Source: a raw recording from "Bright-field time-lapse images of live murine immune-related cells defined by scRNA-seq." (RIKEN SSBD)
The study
The depositors filmed single live mouse cells in bright field, then isolated each with an automated cell picker and profiled it by single-cell RNA sequencing, which gave its type. One set covers three cell lines (T cell, leukemia, hematopoietic progenitor); the other covers primary peripheral blood mononuclear cells (CD4+ T, CD8+ T and B cells).

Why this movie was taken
It is one of many single-cell recordings in the blood cell set, made to pair live images with a sequencing-defined type, and was not chosen for any event. It shows one primary CD8+ T cell; anything else in view is of unknown type. There is no fluorescent marker: grey levels are optical contrast and depend on focus. Single focal plane, Nikon Ti2-E inverted microscope, 20x objective; 30 frames, 1 min apart, 0 to 29 min. The field is a 32 x 32 µm crop, enlarged 4x to 0.08 µm per pixel (originally 0.32), with fixed contrast and no frames dropped or averaged. The crop appears re-centred on the cell in each frame (inferred), so travel cannot be read and neighbours or debris may shift. No treatment, stimulus or control is recorded; medium, temperature and substrate are unknown.

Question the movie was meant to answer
What do the shape, outline and internal texture of a live CD8+ T cell look like over half an hour, and do they change?

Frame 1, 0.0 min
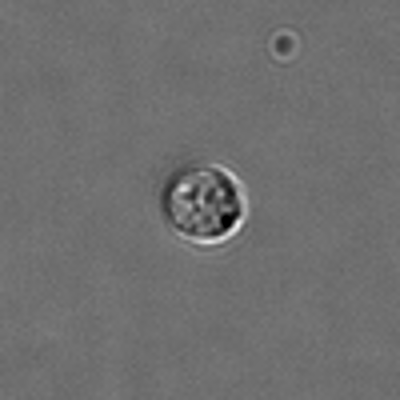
This CD8+ T cell is unpolarised at this moment: it is round, about 6 to 7 µm across, and extends no visible lamellipodium, trailing uropod or bleb. That size fits a small resting lymphocyte, since activation roughly triples T-cell volume in human blood cells (PMC10225623), but one still frame cannot show whether the cell is quiescent or motile.

In such cells the nucleus fills most of the volume, leaving a thin rim of cytoplasm that holds mitochondria, the centrosome, Golgi and a few vesicles. The mottled interior here therefore probably mixes condensed chromatin with overlying organelles, which unlabelled bright field cannot separate. One compact, very dark body sits against the cell margin; it could be a vesicle, lipid droplet or organelle cluster in the cytoplasmic rim, and its identity is open.

Cortical actomyosin tension keeps an unpolarised lymphocyte round, with microvilli too fine to resolve here. Chemokine or adhesion cues can break that symmetry within minutes, and T-cell receptor contact can draw the centrosome and granules toward a target. No such cue is recorded, and the small round object nearby, unidentified, does not touch the cell.

The continuous, smooth edge suggests an intact membrane but does not prove viability. The next half hour tests whether the outline stays round and whether the internal bodies rearrange; re-centring hides migration.

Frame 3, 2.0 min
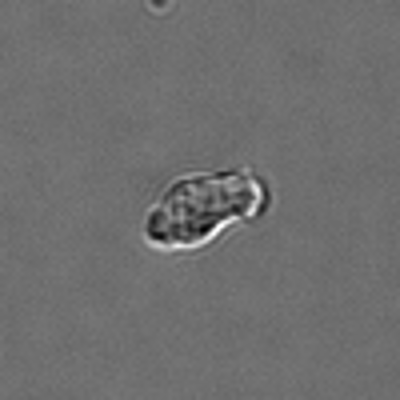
The CD8+ T cell has broken symmetry and polarised: it was still nearly round at 1 min, but by 2 min it is elongated, about 10 µm long and 4 to 5 µm wide, with a bent flank. A change this fast shows it is alive and mechanically active, even if its small size fits a resting cell; resting T cells can be motile too.

In migrating T cells, Rac-driven actin assembly extends the front while RhoA and myosin II contract the rear. Here one end carries a smooth crescent cap free of visible organelles, probably a lamellipodium or bleb-like protrusion. The opposite end narrows into a knob holding dark inclusions, a plausible uropod. The nearby object shifts relative to the cell as if the cell advanced cap-first, but much of that shift came while the cell was round, so drift could explain it.

The internal bodies have rearranged with the deformation, and the original dark body cannot be traced with confidence. The trigger is unknown.

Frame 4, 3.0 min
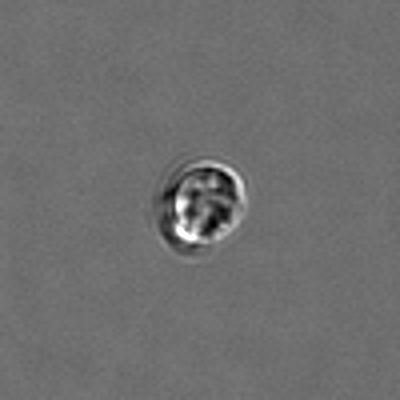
The CD8+ T cell has lost its elongated, polarised form within a minute. The body is again nearly round, about 6 to 7 µm across, with no constricted flank or narrow knob. Losing the shape this quickly suggests that its front and rear were not stably established. Cortical actomyosin probably pulled the cell back together once protrusion or adhesion at the ends weakened, and lymphocytes can cycle between extension and rounding in this way.

The cell is not fully symmetric, because a smooth, organelle-free crescent now wraps the side where the knob had been. If the cell has not rotated, the clear cap has switched ends. This could be a new bleb or lamella as polarity reverses, but rotation or a tilted, out-of-focus edge could look similar.

The interior has coarser, stronger contrast, as expected if rounding thickens the cell and stacks nucleus and organelles, though a focus change would also do this. The nearby object has left the crop, which does not establish migration.

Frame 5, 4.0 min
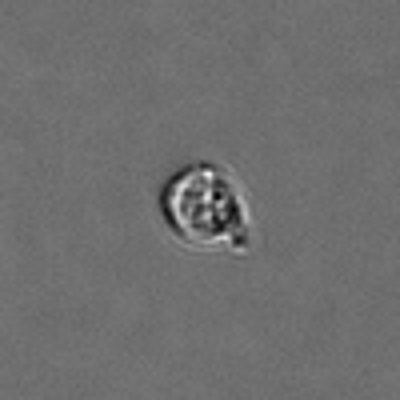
The CD8+ T cell has polarised again, changing within a minute from nearly round to a teardrop about 9 µm long with its knob and 6 to 7 µm wide. Its broad side has a smooth margin, and one flank tapers into a small knob, roughly 1 to 1.5 µm, joined by a narrow neck and holding a dark body. The knob is probably a uropod, where RhoA and myosin II contract the rear, although a retracting adhesion or a stuck particle could look similar.

The knob lies only about a quarter turn from the middle of the clear crescent seen at 3 min, not opposite it. The two frames therefore do not define one front-rear axis: the polarity may have shifted again, or the cell may have rotated.

The darkest inclusions appear in the half nearest the knob. In migrating T cells the centrosome sits just behind the nucleus, at the base of the uropod (PMC2276041), which would fit. However, the same side already looked darkest while the cell was round at 0 and 1 min, so one-sided optical shading is an equally good explanation. The interior looks finer and the crescent is now a thin dark rim, which flattening or a focus shift could explain.

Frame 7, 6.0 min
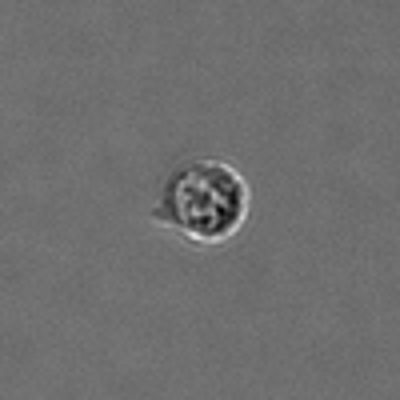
The CD8+ T cell keeps remodelling its cortex without holding a stable axis. By 5 min it stretches to about 9 µm and pushes out a broad, pale, organelle-poor lobe through a sharp collar. By 6 min it is round again, about 6 to 7 µm across, with a thin pointed process roughly 2 µm long on a different flank.

The lobe resembles a bleb or blunt actin protrusion, the nucleus probably staying behind the constriction. The process could be a retraction fibre left as an adhesion lets go, a small uropod or a new protrusion.

From knob to lobe to process, the appendage site moves around the cell within two minutes, each time in the same direction. New protrusions opening at successive sites would do this, but so would a single uropod carried round by a rotating cell. The dark internal bodies cannot decide between them: the side that looks darkest has hardly moved in the rounder frames since 0 min, and the margin opposite it carries a recurring dark rim, a pairing that suggests one-sided optical shading. The 4 min uropod reading therefore stays open.

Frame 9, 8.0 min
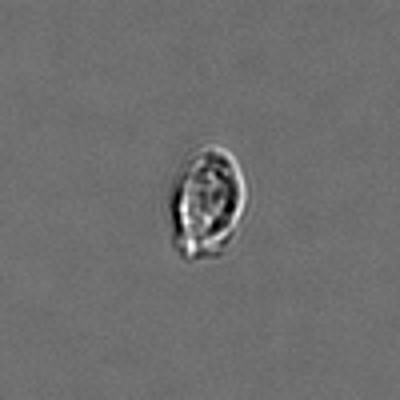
The CD8+ T cell goes through another round of relaxing and polarising. By 7 min the pointed process is gone and the body is round, about 6 µm across, but a small notch with a faint tag remains on the flank that carried it, so the cell probably drew most of it in. By 8 min it is an oval about 9 µm long, with a thin, ragged, organelle-free flange at one end and a smooth, rounded opposite end. The flange emerges close to where the notch lay, so one site on the cortex may have stayed active from 6 to 8 min.

The flange could be an actin-driven lamella or ruffle, with most of the organelles and nucleus held behind it. It could equally be a trailing membrane skirt that contractile myosin II has not yet drawn in. Without readable travel, the front cannot be assigned.

The return to round between elongations suggests that cortical tension repeatedly overcomes its protrusions, probably because adhesion or a guiding cue is weak, though neither is recorded. The dark rim stays on the same flank despite the changing shape, strengthening the optical-shading reading over a biological front.

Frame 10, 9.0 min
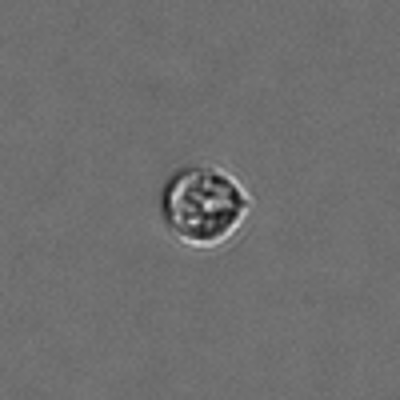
The CD8+ T cell has contracted again: within a minute the 9 µm oval becomes a nearly round body about 6.5 µm across, and the ragged flange is gone. A flange lost this fast was not a stable leading edge. Cortical myosin II probably drew it in, although an edge-on or out-of-focus sheet could also disappear from view.

The rounding is incomplete. One flank, well off the old long axis, tapers to a short beak of about 1 µm, with dark material reaching into its base. The nearly straight sides look like a cortex tented at one point, perhaps pulled by a remaining adhesion or pushed out by a small actin bundle; a still frame cannot tell which.

Elongation has now appeared at 2, 5 and 8 min, each followed by rounding. Detached or weakly adherent cells can show repeated cortical contractions, but three rounds sampled once a minute do not establish a rhythm. The coarser interior again fits a thicker, rounded cell or a focus change.

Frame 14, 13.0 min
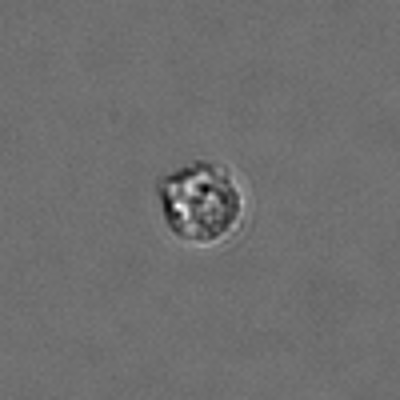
The CD8+ T cell keeps protruding and retracting locally, but its body no longer elongates. By 10 min the beak has given way to a pale fringe, and a dark-filled knob about 2 µm across hangs by a narrow neck from the adjacent flank. This recalls the uropod-like knob at 4 min, but it too is brief: by 11 min only a ragged fringe and small bump remain on a round body. Cortical myosin II probably drew it in, although rotation or shedding could also hide it.

The cell is compact and smooth at 12 min, then by 13 min grows angular, ragged edges on a flank that had been smooth, perhaps small actin ruffles or adhesion points. The cortex thus remains active on several sides without choosing a lasting front. A round cell at 11 min argues against a regular three-minute elongation cycle.

The intense internal spot at 12 min does not persist in place. Organelle movement, rotation or lensing by the rounded cell could explain it.

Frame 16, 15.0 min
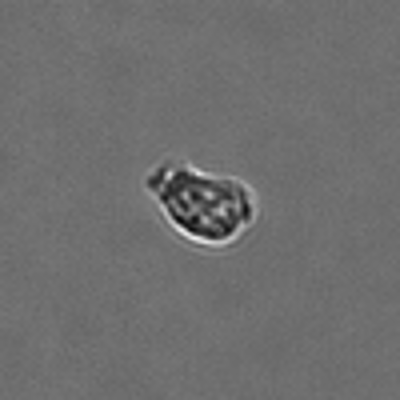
The CD8+ T cell resumes whole-body elongation, so the compact form from 11 to 13 min was a pause rather than an end to polarisation. At 14 min it is slightly oval, its angular edges smoothed away, with a dark knob of about 1 µm on one flank. By 15 min it is about 9 µm long and 5 µm wide, with one flank indented and a dark-tipped knob on a short neck at nearly the opposite end.

Cortical myosin II probably squeezes the body while actin or pressure pushes an end outward. The new knob could be a uropod and the broad, pale-rimmed opposite end a front, but travel is unreadable. The earlier knob may have been absorbed, leaving the dark margin near its old site, while another formed; rotation between frames is equally possible.

The dark flank rim at 14 min gives way to a bright halo, so fixed one-sided shading alone no longer suffices; a change in cell height, tilt or focus probably contributes, and may explain the more mesh-like interior.

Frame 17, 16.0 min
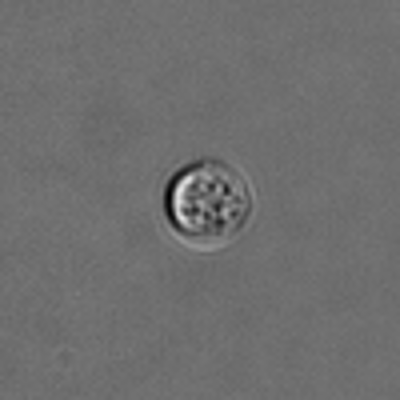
The CD8+ T cell has abandoned its elongated shape within a minute, rounding into a smooth disc about 7 µm across. The dark-tipped knob and the flank indentation are both gone, so no rear structure is visible to hold an axis. Loss of adhesion or protrusion probably let cortical actomyosin tension pull the cell round. The knob was probably absorbed, but it could also have been shed or turned above or below the cell by rotation, so its disappearance, like that of the knobs at 4 and 10 min, does not settle whether it was a uropod.

Internal bodies now appear as separate dark granules scattered through the cell, giving no hint of a front-rear axis. They could be mitochondria, vesicles or chromatin clumps. A pale, granule-free crescent lies along one margin, perhaps clear cytoplasm or a shallow bleb. The thick dark rim flanked by a bright inner band has returned with rounding, supporting an optical effect of the cell's height or focus, which may also explain the sharply changed texture. The abrupt change also leaves a small chance that re-centring picked up another cell.

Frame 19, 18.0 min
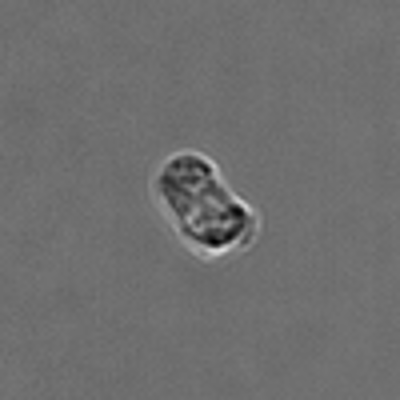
The CD8+ T cell polarises again after a brief rounded phase, so the smooth disc at 16 min was another pause. At 17 min it is still round, about 6 µm across, but a dark oblique line crosses one flank, perhaps a cortical fold or an overlapping protrusion. By 18 min the cell is a capsule about 9 µm long and 5 µm wide, with a shallow waist on that same flank. The fold may therefore mark where myosin II began to draw the cortex in.

The darkest bodies now line one end, on the side where a dark spot sat at 17 min, and a thin, pale flange projects beyond them. This could be a lamella or a trailing membrane skirt, so the front remains unassigned. The scattered granules of 16 min did not persist as a pattern.

As at 15 min, elongation replaces the thick dark rim with a bright halo, strengthening the link to cell height or focus. The return to a familiar shape makes a cell swap at 16 min less likely.

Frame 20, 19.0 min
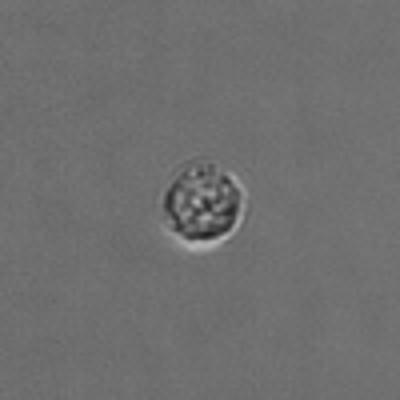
The CD8+ T cell has rounded up again within a minute, drawing the 9 µm capsule into a disc about 6 to 6.5 µm across and losing its waist and terminal flange. A rounder, taller cell can hold a similar volume in this smaller footprint, so no fluid loss is needed. Cortical actomyosin tension probably pulled it in once the waist and end protrusions relaxed, as after the 15 min elongation.

The rounding is not quite complete. The dark margin is interrupted on one side, where small granules reach a faint outer contour, perhaps a shallow bleb or thin lamella, and a small notch marks another flank. Inside, the dark end cluster has given way to scattered bodies with some dark material still along the same side, so organelle polarity, if real, was brief; focus or rotation could also reshuffle this texture.

A bright crescent persists beside the rounded cell, so the earlier link between the halo and elongation now looks weaker.

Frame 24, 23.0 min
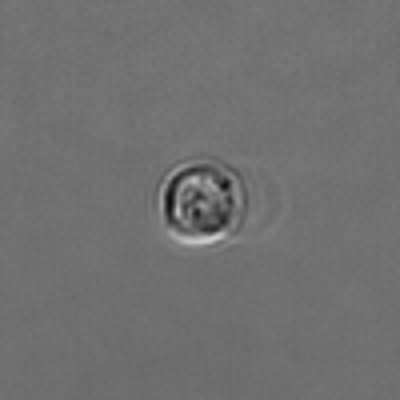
The CD8+ T cell goes through another elongation and rounding, with its protrusions shifting place. At 20 min it is an oval about 9 µm long with a granular, ragged tip. By 21 min it has shortened to about 7 µm, and at 22 min a folded, ruffled protrusion rises from another flank. Rac-driven actin assembly probably builds these folds, although a loosely retracting uropod could look similar. By 23 min they are gone and the body is round, about 6 µm across, probably pulled in by cortical myosin II.

A faint, dome-like contour now reaches about 3.5 µm beyond one side. That is well outside the cell's own diffraction rings, which lie only about 1 to 1.4 µm beyond its bright edge, so a large clear bleb or a very thin lamella is likelier, though an out-of-focus object could also produce it. A ballooning bleb can precede death, so its persistence matters; the preceding activity argues for a living cell until then.

A compact dark body lies at the margin at 20 and 23 min, but it cannot be followed between them.

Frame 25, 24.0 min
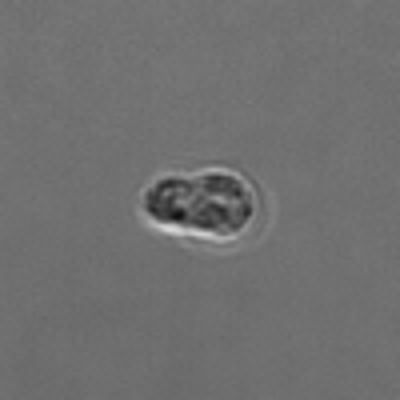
The CD8+ T cell has elongated again within a minute, going from a 6 µm disc to a two-lobed body about 9 µm long. The larger lobe is about 5 µm wide and the smaller about 4 µm, with an indentation on one flank between them. Local myosin II contraction probably pinches the cortex there while the contents are pushed toward both ends. Unlike the pale lobe at 5 min, both lobes hold dark, textured material, so organelles and perhaps part of a deformed nucleus extend across the waist. The speed and modest total size argue against division or a second cell.

The faint dome seen at 23 min is still there, with about the same curvature, but the larger lobe now fills most of it, leaving a clear gap of only 1.3 to 2 µm. The gap is widest beside the lobe's lower-curvature flank, so the contour is not simply an outline of the lobe. A thin lamella into which the body has moved would fit, although diffraction contributes at this spacing; nothing has ballooned. This vigorous reshaping supports a living cell. Neither end is clearly a front, and the darkest body, now in the smaller lobe near the waist, cannot be matched to one at 23 min.

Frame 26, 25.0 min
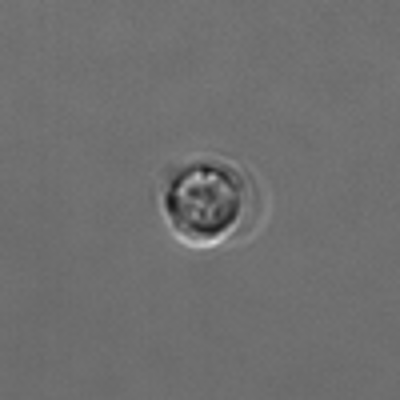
The CD8+ T cell has pulled its two lobes back into a single round body about 6 µm across within a minute. The waist is gone and no second cell is left behind, which strengthens the case against division or two touching cells at 24 min. Cortical myosin II probably relaxed at the waist while tension across the whole cortex drew both ends in. A small dark notch interrupts the margin on the flank that was indented; it could be a remnant of that fold, or a granule seen at the edge.

The dome-like contour stays in place as the body withdraws, so the clear gap widens again to about 2 to 2.5 µm beyond the larger lobe's former side. It has kept the same side and about the same curvature since 23 min without growing, which argues against a ballooning, pre-death bleb. A thin lamella left spread as the body retracts would fit; diffraction alone would keep a fixed distance from the body's edge, so it explains this less well.

A dark body sits at the margin on the smaller lobe's former side, but its identity with the earlier one is unproven.

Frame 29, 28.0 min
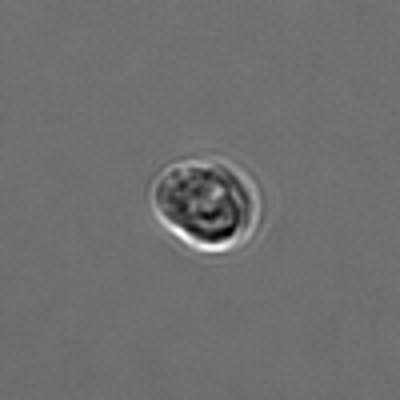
The CD8+ T cell stays round for two minutes while reshaping one margin, then stretches modestly into an oval. At 26 min several uneven, nested contours extend about 2 µm from the 6 µm body and end in a corner. They do not follow its outline as simple diffraction should, so a thin, folded lamella, probably actin-supported, now seems likelier. By 28 min this fringe has narrowed to a layered rim of about 1 µm and the body is about 8 µm long and 6 µm wide. The sheet may have retracted or the body spread into it; re-centring hides which. The rim lies mainly along a long side, so it does not mark a clear front.

A small dark spot recurs near the same margin from 25 to 28 min, favouring a peripheral granule over the fold remnant suggested at 25 min and arguing against large rotation. The deeper texture changes each minute, as organelle movement or focus could explain. The fringe has shrunk rather than ballooned, which further weakens the pre-death bleb reading.

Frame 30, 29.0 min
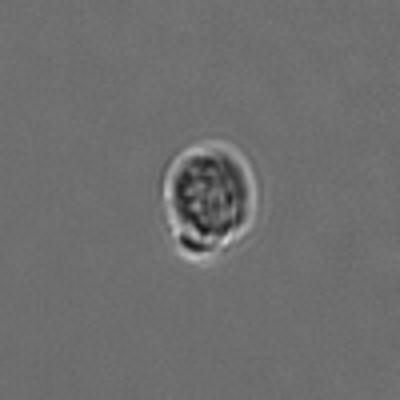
The CD8+ T cell pushes out a new lobe in the last minute, still without settling on a front. The body is now an oval about 8 µm long, including the lobe, and 6 µm wide, its long axis turned steeply from that at 28 min. At one end a cap about 3 µm wide and 1.5 µm long bulges past notches on both sides, with a pale band separating it from the granular body. It resembles the 5 min lobe: probably a bleb or blunt actin protrusion, with the nucleus and most organelles held behind a contracted collar. Its dark crescent could be dense contents or edge shading, and a uropod remains possible.

The layered rim persists along the same long side, favouring reshaping over whole-cell rotation and supporting a thin lamella there. The peripheral dark spot cannot be matched with confidence.

Across the half hour, this cell changed outline almost every minute with little lasting net change in size, so its round start was one phase of an active, unstably polarised cell.

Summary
This CD8+ T cell behaves as a small lymphocyte whose cortex repeatedly breaks symmetry and then pulls itself round. It starts as a smooth disc 6 to 7 µm across (0 min) and elongates to about 8 to 10 µm near 2, 5, 8, 15, 18, 20 and 24 min. Each time it returns to a compact form, usually within a minute. From 11 to 13 min it stays compact, so the cycle is not regular. Small processes come and go on different flanks, such as the point at 6 min and the dark-tipped knob at 15 min. A faint outer contour lies beside the cell from 23 to 25 min and a constricted lobe emerges at 29 min.

In other T cells, Rac-driven actin extends the front while Rho signalling and actomyosin contract the rear (PMC2808253), and cortical tension returns deformed, freshly isolated human cells to round in 1 to 2 min (PMC10225623). The same balance probably operates here, without a lasting front, perhaps because adhesion or a guiding cue is weak. No molecule was visualised.

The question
The movie answers partly. The outline clearly changes: the cell is a smooth disc at 0 min, round with a pointed process at 6 min, elongated and indented with a knob at 15 min, round again at 23 min and oval with a lobe at 29 min. The texture also changes, from mottled with one very dark marginal body (0 min) to mesh-like (15 min) and granular (29 min). Its cause is unresolved, because cell height, rotation, focus and one-sided shading alter contrast, and one-minute sampling prevents tracking most bodies. Travel cannot be read. One cell cannot show what is typical: other CD8+ recordings in the set range from nearly round throughout to long and many-processed, and a round B cell also shows brief small processes.

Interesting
1. The protrusion site shifts between flanks (6, 15 and 29 min). Polarity may be searching without a stable cue. I am confident the shape is unstable, but cannot tell whether sites move or the cell rotates, because the internal pattern cannot be matched from minute to minute. Uncropped, faster movies with actin and myosin reporters, on ICAM-1 with or without chemokine, would test this; varying illumination would check for a light response.

2. The cortex forms waists and collars (5, 24 and 29 min). Local myosin II contraction may squeeze contents past the nucleus, or pressure may inflate a bleb. The constrictions are clear; the mechanism is a guess. Nuclear dye, an actin reporter and blebbistatin (in its non-phototoxic form) could separate these.

3. A faint contour extends about 3.5 µm beyond the round body at 23 min and keeps its curvature to 25 min while the body stretches into it and withdraws, with a ragged fringe at 26 min. It could be a thin lamella left as the body retracts. Confidence is moderate: diffraction alone fits poorly, but an out-of-focus object is not excluded. A membrane dye with TIRF or interference reflection, plus a focus series, would decide.

